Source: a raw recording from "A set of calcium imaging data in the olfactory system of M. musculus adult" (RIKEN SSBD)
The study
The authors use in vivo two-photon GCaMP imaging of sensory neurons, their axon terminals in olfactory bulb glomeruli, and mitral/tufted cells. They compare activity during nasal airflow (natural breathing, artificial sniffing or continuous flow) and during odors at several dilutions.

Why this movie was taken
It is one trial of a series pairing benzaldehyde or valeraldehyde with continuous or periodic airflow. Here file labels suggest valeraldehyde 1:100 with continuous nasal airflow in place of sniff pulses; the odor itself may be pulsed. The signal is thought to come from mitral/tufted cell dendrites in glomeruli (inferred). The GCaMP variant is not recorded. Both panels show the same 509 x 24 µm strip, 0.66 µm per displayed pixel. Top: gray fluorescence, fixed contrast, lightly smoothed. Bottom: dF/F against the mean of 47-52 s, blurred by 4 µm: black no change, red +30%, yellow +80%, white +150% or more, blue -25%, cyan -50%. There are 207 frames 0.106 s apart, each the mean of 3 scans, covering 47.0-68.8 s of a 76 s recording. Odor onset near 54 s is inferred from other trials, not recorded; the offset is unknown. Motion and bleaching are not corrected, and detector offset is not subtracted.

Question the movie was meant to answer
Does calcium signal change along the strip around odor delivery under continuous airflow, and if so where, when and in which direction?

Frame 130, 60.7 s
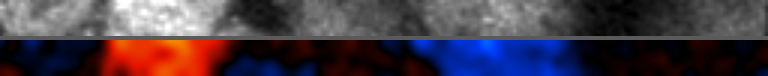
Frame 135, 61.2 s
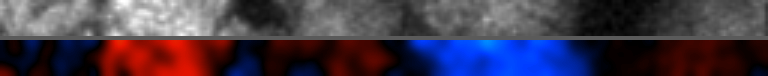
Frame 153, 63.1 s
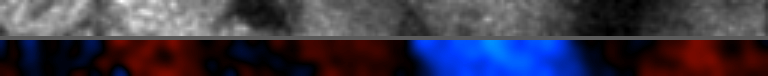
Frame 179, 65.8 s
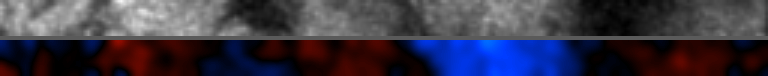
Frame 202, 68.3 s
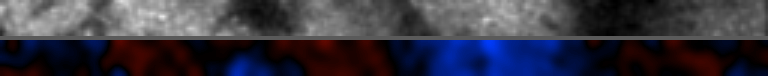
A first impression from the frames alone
A glomerulus excited by odor pulses turns to deep, slowly recovering suppression when the pulses stop. Seen: dendritic calcium goes from about the pre-odor level at the tenth pulse (60.2 s) to about -17% at 60.7 s and -27% by 61.7 s. It is still near -15% at 68.8 s. The deepest phase follows the last pulse, so suppression is unmasked or grows as excitation is withdrawn. The first glomerulus barely dims and the dim neighbour brightens, so bleaching or a strip-wide focus change cannot explain it. Inference: continuous flow maintained tonic firing that odor left depressed for many seconds, too long for one burst of fast GABA-A inhibition. Sensory neuron adaptation, GABA-B or dopamine action on terminals, or cell-intrinsic afterhyperpolarization are candidates. If airflow itself sets the tonic level, brief odor exposure would leave a glomerulus-specific trace in airflow coding.

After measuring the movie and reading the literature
Odor leaves one glomerulus depressed, sniff rhythm shifted
In 4 of 4 valeraldehyde trials one bright odor-processing unit (glomerulus) of a mouse olfactory bulb fell well below its resting calcium level for at least 8 seconds after ten odor pulses, and in the 2 of 2 trials where sniff-like air pulses went on, its small sniff-locked rhythm came back about 140 degrees out of step with before, while the four other glomeruli measured kept theirs.

What cannot be settled comes first: there are no blank trials, no sensory-input channel and no stimulus record, and everything comes from one field. The cause is therefore inference.

Mitral/tufted dendrites in the strip's brightest glomerulus respond to each of ten valeraldehyde pulses, then fall far below their pre-odor level. The dF/F panel reproduces the first reader: -19% at 60.7 s, -27% at about 62 s, -15% at the end. The gray panel gives -42% at the trough because its display offset differs, so depth is uncertain. Nearly every pixel of the glomerulus falls while neighbours are flat or rise. It repeats in 4 of 4 valeraldehyde trials. In 2 of 2 benzaldehyde trials, which hardly excite this glomerulus, there is only a shallow -11 to -15% without a post-odor fall.

Suppression does not start when pulses stop: between pulses, calcium is already up to 17% below baseline (gray). I first read the later fall as unmasking alone, but a nested fit with extra growth at offset did better in 2 of 2 continuous trials. The first reader's 'unmasked or grows' is best kept as both. Recovery takes roughly 10-20 s by extrapolation. Continuous airflow is not needed, since 2 of 2 periodic trials show the drop. Excitation is not sufficient, since other excited glomeruli stay above baseline.

The periodic trials add something. Clean-air pulses still modulate the depressed glomerulus at 99 and 84% of the earlier amplitude, but its phase has moved by 146 and 140 degrees (2 of 2 trials, 1 glomerulus). The other four glomeruli moved by 13 degrees or less, and the new phase holds from 61.5 to 68.8 s. The result does not depend on the assumed period, and frame averaging treats all glomeruli alike. Against a circuit change: the added rhythm shrinks slightly and lags the odor response by about 85 ms, as weak residual odor might; and it matches the second glomerulus's airflow phase, as stray light would. Stray light is unlikely, because borders are weak and the rhythm follows the glomerulus's own brightness, though the right edge carries half the amplitude. Residual odor is not excluded. My inference is loss of a tonic, sniff-inhibited component.

The nearest paper opened, PMC8059884, reports suppressed mitral/tufted calcium with suppressed glutamate; inhalation-linked suppression and phase shifts during odor are also published. Left as possibly new is the lasting phase shift after odor. The probable source, Iwata et al. 2017, could not be read, so it may already show this. The depression is real and a new case of a known kind.

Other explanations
1. Residual valeraldehyde drives a weak excitation at each sniff. Not excluded (0.25). For: the added post-odor rhythm lags the odor-added rhythm by 51-53 deg (about 85 ms), as a weaker odor might, and shrinks slightly. Against: it declines only from 0.125 to 0.111 and 0.119 to 0.114 of F0 over 7 s, and its phase lies within 7 and 12 deg of the second glomerulus's pre-odor airflow phase. No odor sensor trace exists.
2. Out-of-focus light from neighbours supplies the rhythm. That phase match with the second glomerulus also speaks for this. Against: border and vessel gap carry 0.004-0.006 versus 0.028-0.031 inside; amplitude follows local brightness (r 0.66-0.68) at uniform phase. The outer right edge does carry 0.014-0.016. 0.1; cannot explain the mean drop.
3. Sensory adaptation or reduced glutamate release. For: in a published dual-colour study most dendritic suppression goes with reduced glutamate. Against acting alone: near-normal rhythm amplitude at a new phase. 0.3 as contributor.
4. Afterhyperpolarization, GABA-B, dopamine: untestable here. Offset deepening is compatible with them. Excitation alone is not sufficient: the second and far-end glomeruli stay above baseline, and benzaldehyde holds the second at about +110-125% to the end.
5. Focus, drift, bleaching: neighbours flat or rising, repeats in low-drift trials. Under 0.03.
6. Continuous flow as the source of tonic firing: not required.

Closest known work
Nearest opened: PMC8059884 (passages): mouse M/T glomerular glutamate and calcium imaging; suppressive calcium responses nearly always come with suppressed glutamate, including below baseline. Same: odor suppression of dendritic calcium. Left as new: suppression outlasting odor by over 8 s in a glomerulus that the same odor excites, and the sniff-phase change.
PMC6597857 (passages): inhalation of clean air can phasically suppress M/T cells; odor suppression rare and baseline-dependent. Differs: no lasting post-odor change in passages read.
PMC7378796 (passages): mitral and tufted cells prefer opposed sniff phases; putative mitral cells shift phase during odor. Differs: during odor, not afterwards.
PMC5719977 (passages): mitral adaptation to 40 s odor; no match for post-offset terms.
PMC13116878 (passages): stable basal glomerular activity, partly airflow-driven, permitting graded decreases.
PMC6397952 (passages): M/T responses to concentration decrements. PMC4672005, PMC3610170, PMC8275716 (passages): no lasting post-odor suppression in passages read.
PMC4585128 (opened, no matching terms): habituation through reduced peripheral input. PMC4463813 (abstract only): mitral afterhyperpolarization.
Patterson et al. 2013, odor afterimage: seen only in a reference list, not opened; a likely prior report of post-odor states.

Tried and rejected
Drift, focus, bleaching: rejected. Suppression starting only at odor end: rejected by inter-pulse minima; that model cannot dip below baseline during odor by construction. Pure unmasking: not kept, since growth at offset fits better in 2 of 2. Need for continuous flow: rejected. 'Any excited glomerulus is later suppressed': rejected. Clock slip or a wrong assumed period as cause of the phase change: rejected. Excerpting and averaging: every frame averages 3 scans and is smoothed, 0.106 s against a 0.6 s period, the same for all glomeruli, so this blurs but cannot shift one glomerulus; the excerpt 47-68.8 s sets the baseline and hides full recovery. Texture correlation fell in the region (0.99 to 0.71); not decisive, since activity changes texture and the active second glomerulus fell too.

